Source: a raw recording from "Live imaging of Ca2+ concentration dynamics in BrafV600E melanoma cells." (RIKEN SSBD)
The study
The authors ask what triggers Ca2+ transients in mouse tumour cells, used as a proxy for prostaglandin E2 secretion. They image tumours in living mice and cultured melanoma cells, parental or lacking the thromboxane A2 receptor (Tbxa2r knockout).

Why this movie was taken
It is one of a set of 3-minute recordings made in sequence in six dishes as medium, then thromboxane receptor agonists, were added. Here serum-starved parental BrafV600E mouse melanoma cells expressing GCaMP6s receive 10 nM I-BOP, a thromboxane A2 receptor agonist. The moment of addition is not recorded (inferred: around the start). A medium-only recording was made in this dish about 4 min earlier; no washout is recorded. Wide-field, 40x, 19 frames about 10 s apart (4 s exposure), 0 to 181 s, 0.568 µm per pixel, binned and lightly smoothed. Left: GCaMP6s in grey, brighter when cytosolic Ca2+ rises. Right: dF/F of the same field, black (0) through red and yellow to white (1 or more). F is each pixel's 20th percentile over the movie, and field-wide brightness changes were subtracted, so a rise lasting the whole movie is hidden; movement and focus shifts can also appear.

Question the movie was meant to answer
Does cytosolic Ca2+ change in parental melanoma cells given 10 nM I-BOP and, if so, in which cells and when?

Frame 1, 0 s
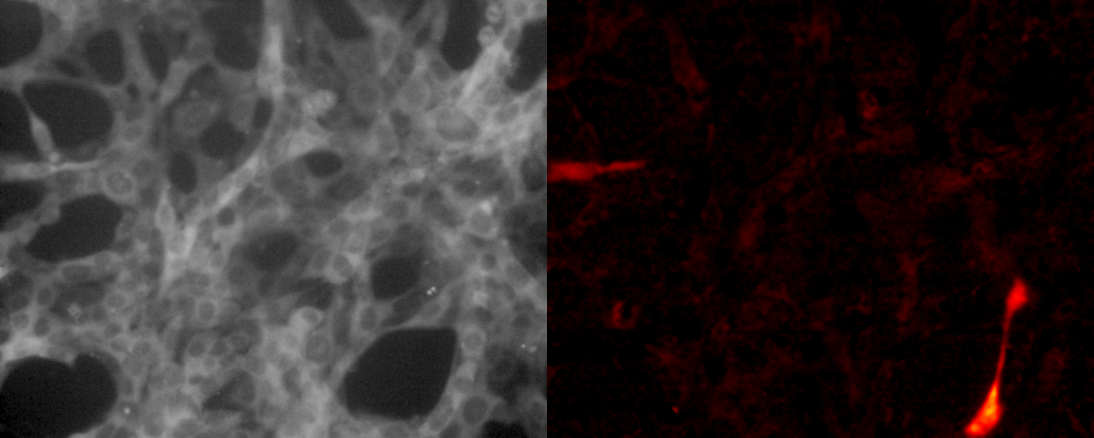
These parental BrafV600E melanoma cells form a crowded, partly overlapping sheet around cell-free gaps, with rounded, polygonal and long spindle-shaped cells. GCaMP6s fills their cytoplasm and leaves many nuclei as darker discs, so it mainly reports cytosolic Ca2+. In other cells, the thromboxane A2 receptor couples largely through Gq: phospholipase C makes IP3, IP3 receptors release Ca2+ from the endoplasmic reticulum, and pumps then clear it. Raised Ca2+ can activate cytosolic phospholipase A2, which frees arachidonic acid for prostaglandin synthesis, hence its use here as a proxy for PGE2 secretion. I-BOP tests whether engaging this receptor is enough to start that Ca2+ response.

Ca2+ is already raised in a few cells, while most sit close to their own baselines. The clearest is a slender cell near the large lower-right gap, whose swollen ends and thin connecting process all show elevated dF/F, strongest at the lower end; it could also be two touching cells. A spindle-shaped process at the left edge shows a weaker rise. With addition time unrecorded, these could be spontaneous transients or early agonist responses. The faint patches elsewhere are too weak to call Ca2+ signals, and a sustained rise shared by all cells would be hidden.

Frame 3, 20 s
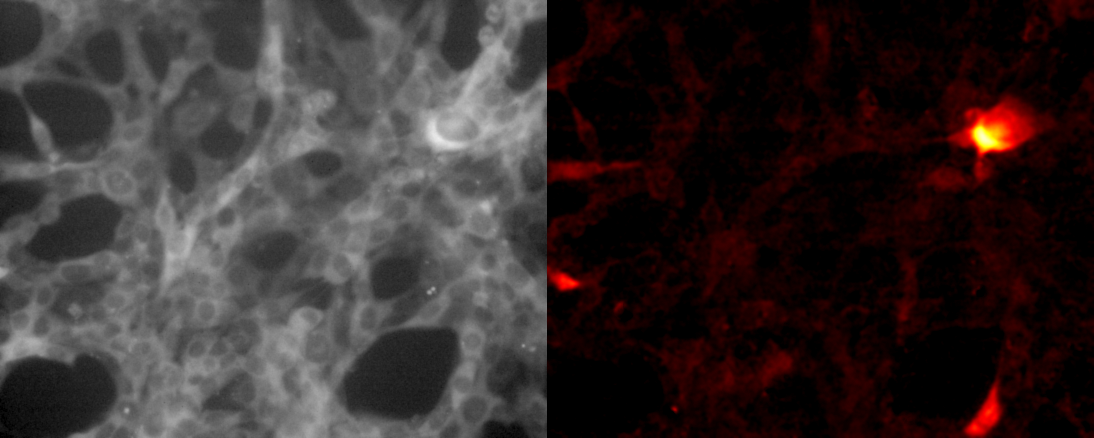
A large cell near the upper-right gap has fired a strong Ca2+ transient, rising mostly within one 10 s interval after a faint increase at the same place. Such speed fits IP3-driven release from the endoplasmic reticulum with possible Ca2+ entry, but neither source is measured here. dF/F peaks in a crescent of cytoplasm beside the nucleus and is lower across the rest of the cell; release may be stronger there, or overlapping quiet cells may dilute the signal elsewhere. Weaker signal in thin extensions could be its own processes or contacted neighbours.

The slender cell is recovering unevenly: its lower end rose slightly, then fell but remains raised, while the upper end and connecting process returned near baseline. This could be faster local clearance, or two cells. A small cell at the left edge has also switched on, while the spindle process above it fades.

Most cells remain quiet, so the activity is sparse and asynchronous. I-BOP could be triggering the most sensitive cells, but spontaneous firing remains possible.

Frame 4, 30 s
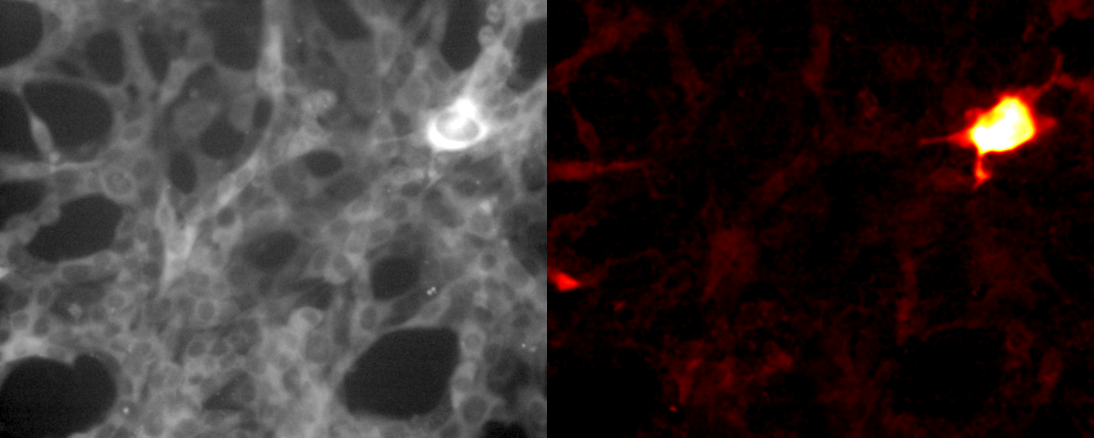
The Ca2+ rise in the large cell near the upper-right gap has spread from the crescent beside its nucleus to the whole cell body, where dF/F now reaches or nears the top of the scale. This weakens the earlier idea that overlapping quiet cells diluted the signal: the crescent was more likely an early, one-sided phase of the rise. In other cells, IP3 receptors sensitised by Ca2+ carry release across the cytoplasm as a regenerative wave; that is probable here, but 10 s sampling cannot resolve a wavefront.

Ca2+ is now also raised in thin extensions to the left, below and toward the upper right, and their continuity with the cell body suggests most are its own processes. The upper-right one forks, and a weaker rise (dF/F about 0.1) continues along it to the right edge, where Ca2+ was near baseline 10 s earlier. That could be the far end of the large cell's own process or a contacted neighbour beginning to respond. The cell bodies packed directly around the large cell stay quiet.

The slender cell's lower end has returned near baseline, completing its recovery, while the small left-edge cell stays raised and the spindle process above it keeps fading gradually. Firing remains sparse, with no synchronous response to I-BOP.

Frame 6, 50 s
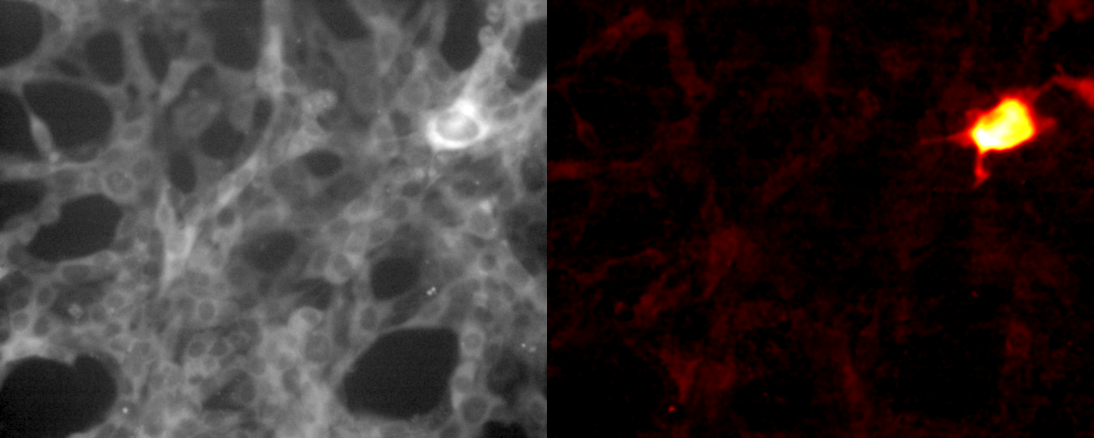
The large cell near the upper-right gap has held its Ca2+ high since 30 s and is only now beginning to clear it. dF/F averages about 0.9 over the cell body at 30 and 40 s and about 0.8 at 50 s, staying highest on the lower-left side; part of the cell is at the ceiling of the scale, so the true peak is unknown. The thin left and lower extensions, which stay below that ceiling, have lost about a third of their signal since 30 s, so the decline probably began before the body shows it. Continued release or Ca2+ entry is probably almost balancing the pumps.

The weak rise at the right edge grows to about 0.2 by 40 s and stays there, filling what is either a neighbouring cell or a broad process. Because a thin, active process links it to the large cell and it lags by about 10 s, Ca2+ could be spreading along the large cell's own process, or a contact-borne or secreted signal could be reaching a neighbour; independent firing would also fit.

The small left-edge cell has returned to baseline, and most other cells remain quiet.

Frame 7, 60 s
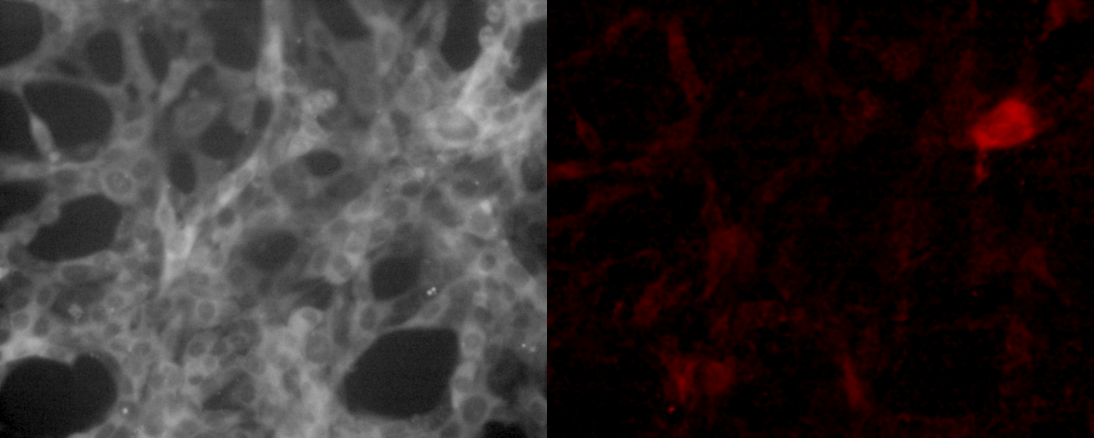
The large cell near the upper-right gap has now cleared most of its Ca2+ in a single 10 s interval, with dF/F falling from about 0.8 to about 0.2 across the whole cell body. The cell thus held a plateau and then recovered almost as abruptly as it fired. Release, and any Ca2+ entry, has probably dropped sharply, letting pumps win; in other cells, high Ca2+ itself helps close IP3 receptors, and partial emptying of the endoplasmic reticulum ends their local release events (PMC7253181). No washout is recorded, so if I-BOP triggered this transient, it ended with agonist probably still present.

The cell's left and lower extensions fall to about a quarter to a third of their 50 s level, much the same proportion as the body, so all parts recover together and nothing shows that thin processes clear faster. The right-edge neighbour or process has also nearly recovered, despite starting about 10 s later. That overlap fits one connected cell, a shared signal or coincidence. No other cell has clearly fired.

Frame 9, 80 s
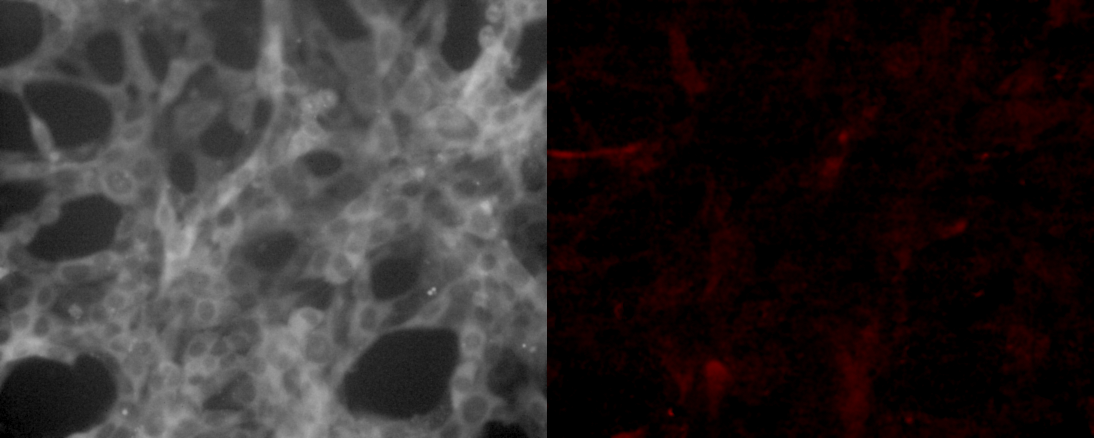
The large cell near the upper-right gap has completed its Ca2+ transient: by 70 s it is close to baseline and it stays there at 80 s, with its lower extension cleared too. The whole event lasted about 50 s, and the cell has not re-fired. Pumps have probably returned most of the Ca2+ to the endoplasmic reticulum or expelled it, and its IP3 receptors may still be refractory. The right-edge neighbour or process also remains quiet.

Small, weak rises have appeared far from that cell. Of two short segments beside the small central gap, the upper one is already raised at 70 s and holds, while the lower one grows by 80 s. A slender patch above the gap to its lower right also strengthens slightly over the same interval. They could be local Ca2+ release in thin processes, or the start of larger transients. A thin line along the left-edge process is probably not Ca2+: it follows one margin of the process, which shifts slightly sideways at 80 s.

All are below about a tenth of the scale on average and scattered, so they show no synchronous response to I-BOP and no spread from the large cell.

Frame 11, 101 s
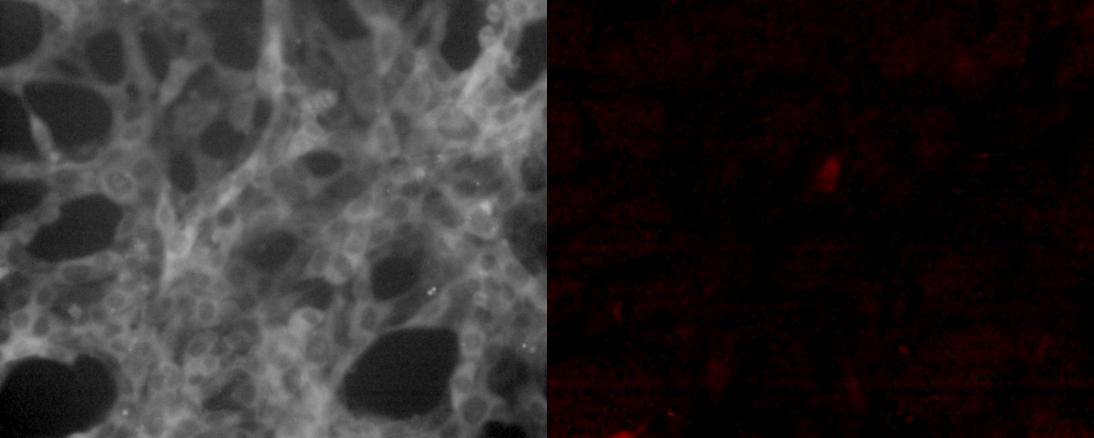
Cytosolic Ca2+ is near baseline in almost every cell, and the weak rises seen at 80 s have mostly faded rather than growing into full transients. The slender patch above the gap to the lower right is gone by 90 s, so it was at most a brief local rise. The line along the left-edge process vanishes in the same 10 s, as expected of a brief sideways shift.

Of the two segments beside the small central gap, the upper one fades while the lower one persists and by 101 s is a compact, slightly stronger patch. A cell at the bottom edge, bordering the lower-left gap, has also been climbing slowly since 80 s, to about 0.1 dF/F with a thin process beside it. Both are probably low-level Ca2+ release that has not become regenerative, and both remain far weaker than the large cell's transient. The bottom-edge cell can do more: it fired strongly in this dish's earlier medium-only recording, without agonist. A faint focus left of the large lower-right gap is present at 90 s and largely fades by 101 s.

The large cell and its right-edge neighbour have not re-fired. With no washout recorded, 10 nM I-BOP is not visibly driving repeated or synchronous transients so far, although a sustained shared rise would be hidden.

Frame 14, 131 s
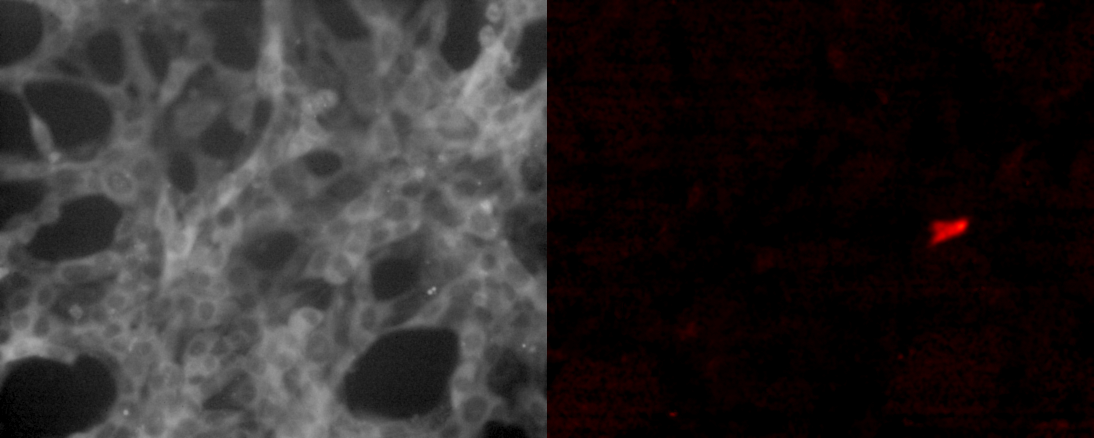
One small, elongated cell with a forked end, above the gap to the lower right of the small central gap, is building a Ca2+ transient gradually. Ca2+ is faintly raised at 111 s, more so at 121 s, then climbs steeply by 131 s to about a quarter of the dF/F scale across the cell and 0.4 at the unforked end. This is slower than the large cell's jump. Weak, local IP3 receptor openings probably accumulated until Ca2+-sensitised release accelerated, though slow Ca2+ entry could also give such a ramp. The slender patch seen at 80 s lay at this cell's unforked end, so that rise may have been a failed first attempt.

The same cell, with the same forked outline, was also active at the start of this dish's medium-only recording, about 4 min before, reaching a somewhat higher dF/F. It therefore does not need I-BOP to fire, and this transient is poor evidence for a response to the agonist.

The signal stays within sharp limits and neighbours remain quiet, so nothing suggests spread. The patch beside the small central gap fades by 121 s without becoming regenerative. The bottom-edge cell edges up to about 0.12 at 111 s and is back at baseline by 131 s. Activity remains sparse and asynchronous.

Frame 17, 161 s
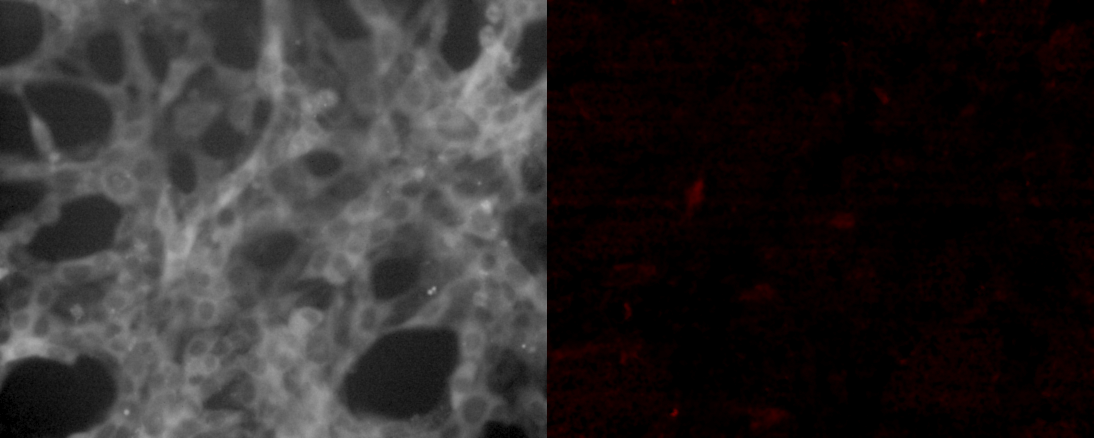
The small forked cell has ended its Ca2+ transient almost as soon as it peaked: dF/F falls to about half by 141 s, evenly along the cell, and is at baseline by 151 s. The whole event, a 20 s ramp and a 20 s fall, lacks the plateau the large cell held. Release was probably smaller and briefer, so pumps overtook it at once, although 10 s sampling could miss a higher peak. Its neighbours never fired.

Ca2+ may be creeping up in a slender cell or process beside the left-hand gap, barely above baseline at 131 s and slightly clearer by 161 s. It resembles the forked cell's early ramp, but is weak enough that a small shift could explain it. A faint patch below the small central gap is new at 161 s, while one toward the lower left at 141 s was gone 10 s later.

The large cell has not re-fired, and activity remains sparse, with no synchronous response to I-BOP.

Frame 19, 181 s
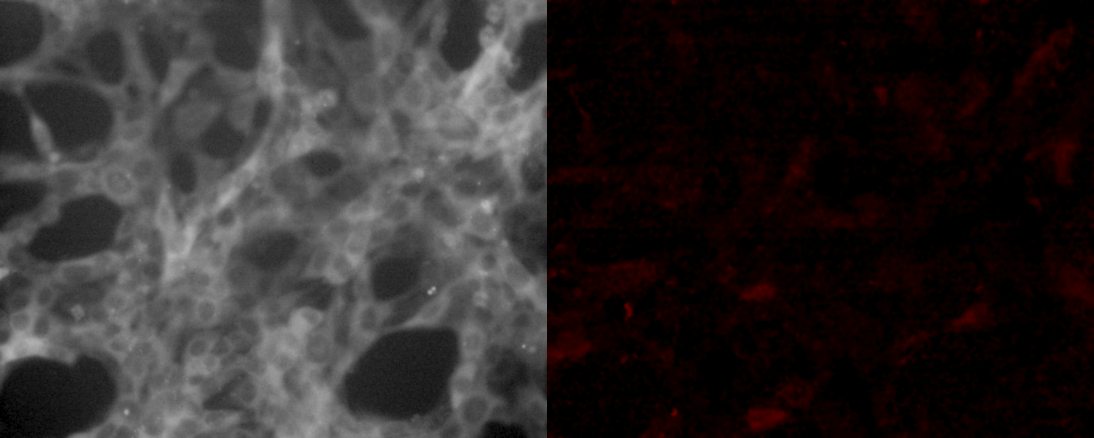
Several scattered cells end the recording with faint rises, but none fires a clear Ca2+ transient. By 171 s dF/F is weakly raised in a process above the large lower-right gap and along spindle-shaped cells beside the upper-right gap. By 181 s a patch near the right edge joins them, while small patches toward the lower left and at the bottom edge strengthen gradually. These could be low-level, IP3-driven release, but their broad, concurrent appearance in overlapping cells also fits a slight focus shift.

The slender cell beside the left-hand gap fades by 171 s and is near baseline at 181 s, so its rise was not the early ramp suggested earlier. The patch below the small central gap also weakens.

Across three minutes, a few parental cells fired at different times, without visible re-firing or a synchronous wave. The medium-only recording of this same field also shows two cells in clear transients, one of them the forked cell, so sparse firing here does not require 10 nM I-BOP. A few extra cells may be agonist-sensitive, but one dish cannot separate that from chance, and a sustained shared rise remains hidden.

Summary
In other cells, thromboxane A2 receptors act through Gq and phospholipase C to make IP3, which releases Ca2+ from the endoplasmic reticulum; pumps then clear it. GCaMP6s reports only the cytosolic Ca2+ here.

In this crowded sheet of melanoma cells, a slender cell (or touching pair) and a left-edge spindle process already had raised Ca2+ at 0 s. The slender cell recovered by 30 s; the spindle process faded gradually, to near baseline by about 80 s. A small left-edge cell was active at 20–30 s and quiet by 50 s. The large cell near the upper-right gap fired at 20 s, first beside its nucleus, filled by 30 s, stayed high to 50 s (partly at the display ceiling), fell sharply by 60 s and was near baseline by 70–80 s. A linked right-edge neighbour or process began to rise at 30 s and was raised at 40–50 s. Later, a small forked cell ramped up from 111 s, peaked near 131 s and recovered by 151 s, while a bottom-edge cell rose weakly at 80–121 s. Other rises were faint. Most cells stayed quiet, and no clear transient visibly repeated.

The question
Partly answered. Cytosolic Ca2+ does change in parental cells given 10 nM I-BOP, but only in about half a dozen, at different times: the slender cell and spindle process (0 s), the small left-edge cell and large cell (20–30 s), the right-edge neighbour (30–50 s) and the forked cell (111–141 s). The frames at 0, 30 and 131 s show this best; at 80 and 181 s there are only weak rises. No synchronous, population-wide transient appears, although I-BOP activates Gq at its human receptor in HEK293 cells with an EC50 near 2 nM (PMC13039517).

The comparison recordings argue against reading these transients as agonist responses. The same field in medium alone shows two clear ones, in the forked cell and, more strongly, the bottom-edge cell. Two other parental dishes given 10 nM I-BOP show only a few weak rises. A Tbxa2r knockout dish at 500 nM I-BOP still shows strong transients in isolated cells, one of them twice. Sparse firing therefore needs neither agonist nor receptor. This dish had more active cells with I-BOP than with medium, so a small effect is not excluded, but the addition time is unknown and a sustained shared rise would be hidden.

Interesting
1. Clear firing is concentrated in the first minute, with only the forked cell afterwards. Both clear transients in the medium-only recording were also under way at its start, so fluid addition or the start of illumination could favour early firing, as could chance; receptor desensitisation need not be invoked. Low confidence with so few events. Test: timed addition of I-BOP or vehicle after a long baseline, in parental and knockout cells.

2. The forked cell looks intrinsically excitable: it was active in medium, then about 4 min later showed a weak rise at its unforked end at 80 s that vanished by 90 s, and ramped into a transient from 111 s. IP3-driven release may need to cross a threshold. High confidence that it is the same cell, low in the mechanism. Test: faster confocal imaging before and after agonist, with IP3 receptor or phospholipase C inhibitors, and Ca2+-free medium.

3. The right-edge signal began about 10 s after the large cell's, through a thin active process. This could be spread within one branched cell, contact-borne or secreted signalling, or coincidence. Low confidence, from one pair. Test: membrane labelling to find the cell borders, then Ca2+ uncaging in single cells with gap-junction, ATP-receptor or cyclooxygenase blockers.

